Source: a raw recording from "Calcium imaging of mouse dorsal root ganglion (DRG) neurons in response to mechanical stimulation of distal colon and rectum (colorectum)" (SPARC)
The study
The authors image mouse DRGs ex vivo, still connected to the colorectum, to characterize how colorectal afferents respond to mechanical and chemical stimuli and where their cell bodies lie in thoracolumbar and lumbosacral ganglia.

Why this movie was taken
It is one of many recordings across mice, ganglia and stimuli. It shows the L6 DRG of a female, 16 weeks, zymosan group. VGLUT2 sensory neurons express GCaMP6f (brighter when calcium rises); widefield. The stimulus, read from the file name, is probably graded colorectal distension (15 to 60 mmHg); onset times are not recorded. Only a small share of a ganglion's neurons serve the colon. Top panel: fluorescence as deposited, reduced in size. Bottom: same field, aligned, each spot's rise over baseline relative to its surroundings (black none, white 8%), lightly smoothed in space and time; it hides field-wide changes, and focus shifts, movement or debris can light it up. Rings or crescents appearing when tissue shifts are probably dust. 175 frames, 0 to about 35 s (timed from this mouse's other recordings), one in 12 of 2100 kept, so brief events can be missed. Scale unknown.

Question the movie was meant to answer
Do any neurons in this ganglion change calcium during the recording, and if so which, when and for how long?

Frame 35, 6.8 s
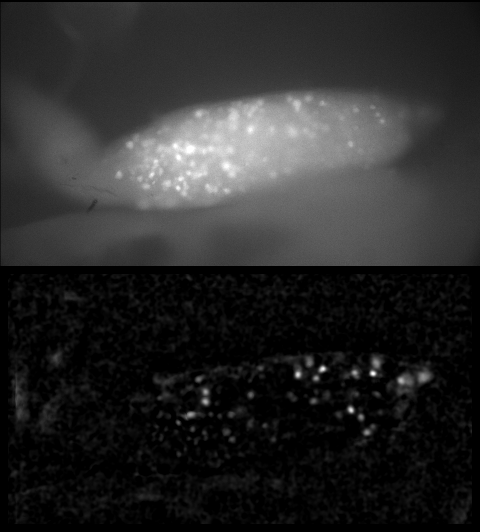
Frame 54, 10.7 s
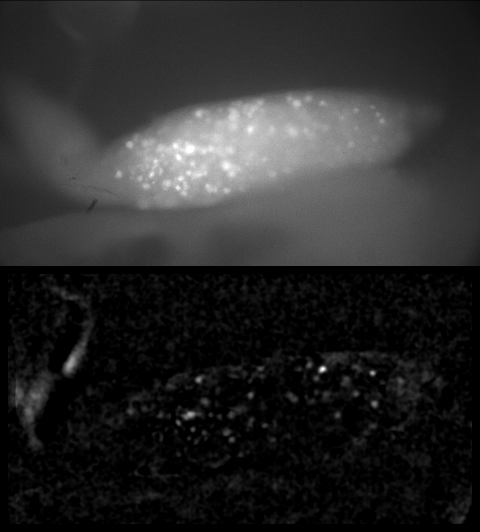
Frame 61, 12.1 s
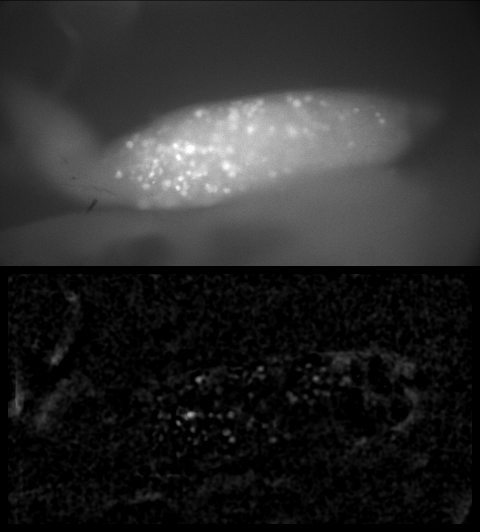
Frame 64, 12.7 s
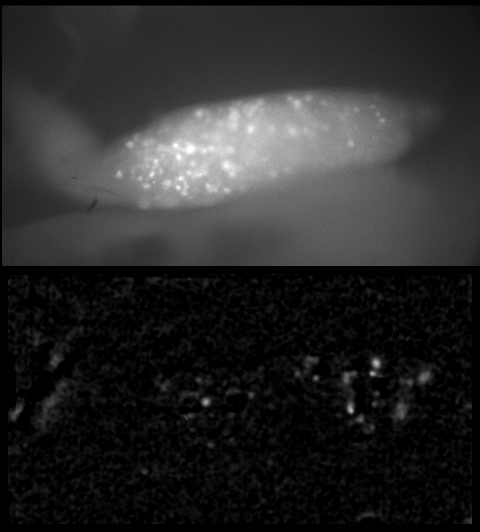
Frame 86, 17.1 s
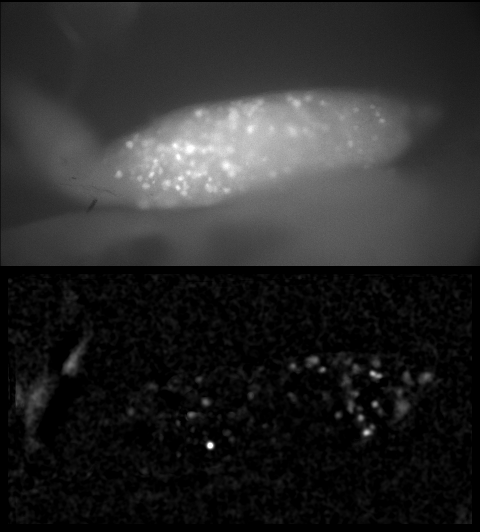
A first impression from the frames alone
Pull-responsive neurons cluster at one end and are mostly dim at rest. Seen: about twenty somata rise with the pulls and nearly all lie at the blunt end. Few confirmed responders appear among the many bright somata at the other end, even in the first pull, when blur was negligible. Several responders stood out poorly in raw fluorescence before they rose. Inference: distension-sensitive afferents may be grouped within L6, and may differ from the bright cells in GCaMP level, resting calcium or depth. Published work reports caudal clustering of high-threshold muscular afferents in L6, but orientation is unknown here.

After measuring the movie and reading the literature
Colon-responsive neurons crowd one end of ganglion
In one recording of one mouse ganglion, 21 of 25 spots that brightened when the gut was first stretched lay at one end, and most were faint at rest, while the bright cells at the other end mostly stayed silent.

The reader saw gut-pull responders at the blunt end of an L6 ganglion, away from the crowd of bright cell bodies. For the first pull this holds. The ganglion then moved one or two pixels and the bright end stayed in focus. Of 25 brightening spots without baseline drift, 21 lay in the blunt half, and the bias does not depend on where the line is drawn. Synthetic responses were recovered equally well at either end. Fourteen spots also darkened, mostly at the bright end, so a few responders may be residue.

The strongest test needs no cell detection. Raw fluorescence at the blunt end rose 2.2-2.9 grey levels while the bright end stayed near zero; the rise persists between the detected spots and fades over about 1.6 s. Scattered light from deeper cells is included, so focus alone does not explain the grouping. Four pulls differing tenfold in displacement gave 2.7-3.9%, which speaks against movement.

Replication is weak. In the three other recordings of this ganglion the diffuse rise is greatest at the same end, but spot positions are not significantly biased in any: 8 of 12, 18 of 41 and 8 of 13 at the blunt end, the second being contaminated by movement. In a second mouse's L6 with few responders, the corresponding end brightened in step with displacement, showing that mechanics alone can produce a rise there. An L5 showed nothing distension-locked. Root traction exciting one end directly remains possible.

Dimness is real but probably ordinary. Blunt-end responders barely stood out at rest, and 4 of 97 visible cell bodies responded. Some responders are bright, and one strong dim responder is at the other end. Quiet GCaMP6f cells are expected to be dim (established knowledge); no cell type is shown. Excitability of the bright cells was not tested.

Image handling: one frame in 12 was kept and size was reduced, so brief events and small neighbours may be lost, but neither step would favour one end. My time averaging and local background subtraction could create spots near moving edges; the unsubtracted fluorescence gives the same answer.

The source paper has no within-ganglion map. PMC6513768 reports caudal clustering of high-threshold muscular afferents in L6, other classes being widespread. Here the grouped cells answer the first step, presumably 15 mmHg, and 13 of 21 also rise under one shear stimulus. Orientation and pressures are unrecorded. This is one ganglion resembling a known pattern, worth testing in oriented saline and zymosan ganglia.

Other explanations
Traction on root or axons exciting one end directly: about 18%. For: tissue moves in all four recordings; in Lyr2 shear the rise is brief and coincides with the movement. Against: 2.7-3.9% over a tenfold displacement range; in Lyr1 shear the signal falls from about 4 to 1-1.5% while displacement holds at 6 px. A saturating, adapting response fits too.
Motion or focus artefact: about 8%. For: right-end sharpness rises about 10% in pull 1; negative spots exist; in the second mouse's L6 a step-like right-end rise of up to 2% follows displacement, so mechanics alone can brighten that end. Against: here the rise decays slowly after the tissue is back, and tissue outside rises only 0.4.
Detection bias from the crowded bright left: about 6%. Against: injection test, raw fluorescence flat, 4 clipped somata.
Left cells damaged or calcium-loaded: about 8% as main cause; not testable without potassium. One left cell at (209,179) rises about 20 grey levels, so not all are silent.

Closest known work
PMC6513768 (opened, passages) is nearest: same laboratory, reporter and pressure steps, 791 afferents. In L6, high-threshold muscular afferents cluster caudally; mucosal, muscular-mucosal and low-threshold muscular are widespread (Figure 6 caption). Same: grouping at one end of L6. Left as new: cells answering the FIRST pull are grouped in one ganglion, and are dim at rest; neither is in the passages read. Its introduction cites tracing studies finding no clustering.
PMC7991386 (opened): method and classes, no within-ganglion map.
PMC11263295 and PMC5898788 (not opened): leads only.

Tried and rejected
Percent thresholds replaced by absolute ones because the right baseline is dimmer. Listing script crashed on formatting. Counting >1.5 spots in shear movies rejected: movement speckle (42 left, 22 right). Lyr2 afterglow peaks contaminated at the left. Pulls 3-4 not used at the left. Later 'new' right-end peaks not called high-threshold cells. Second mouse's right-end rise rejected as mechanical.

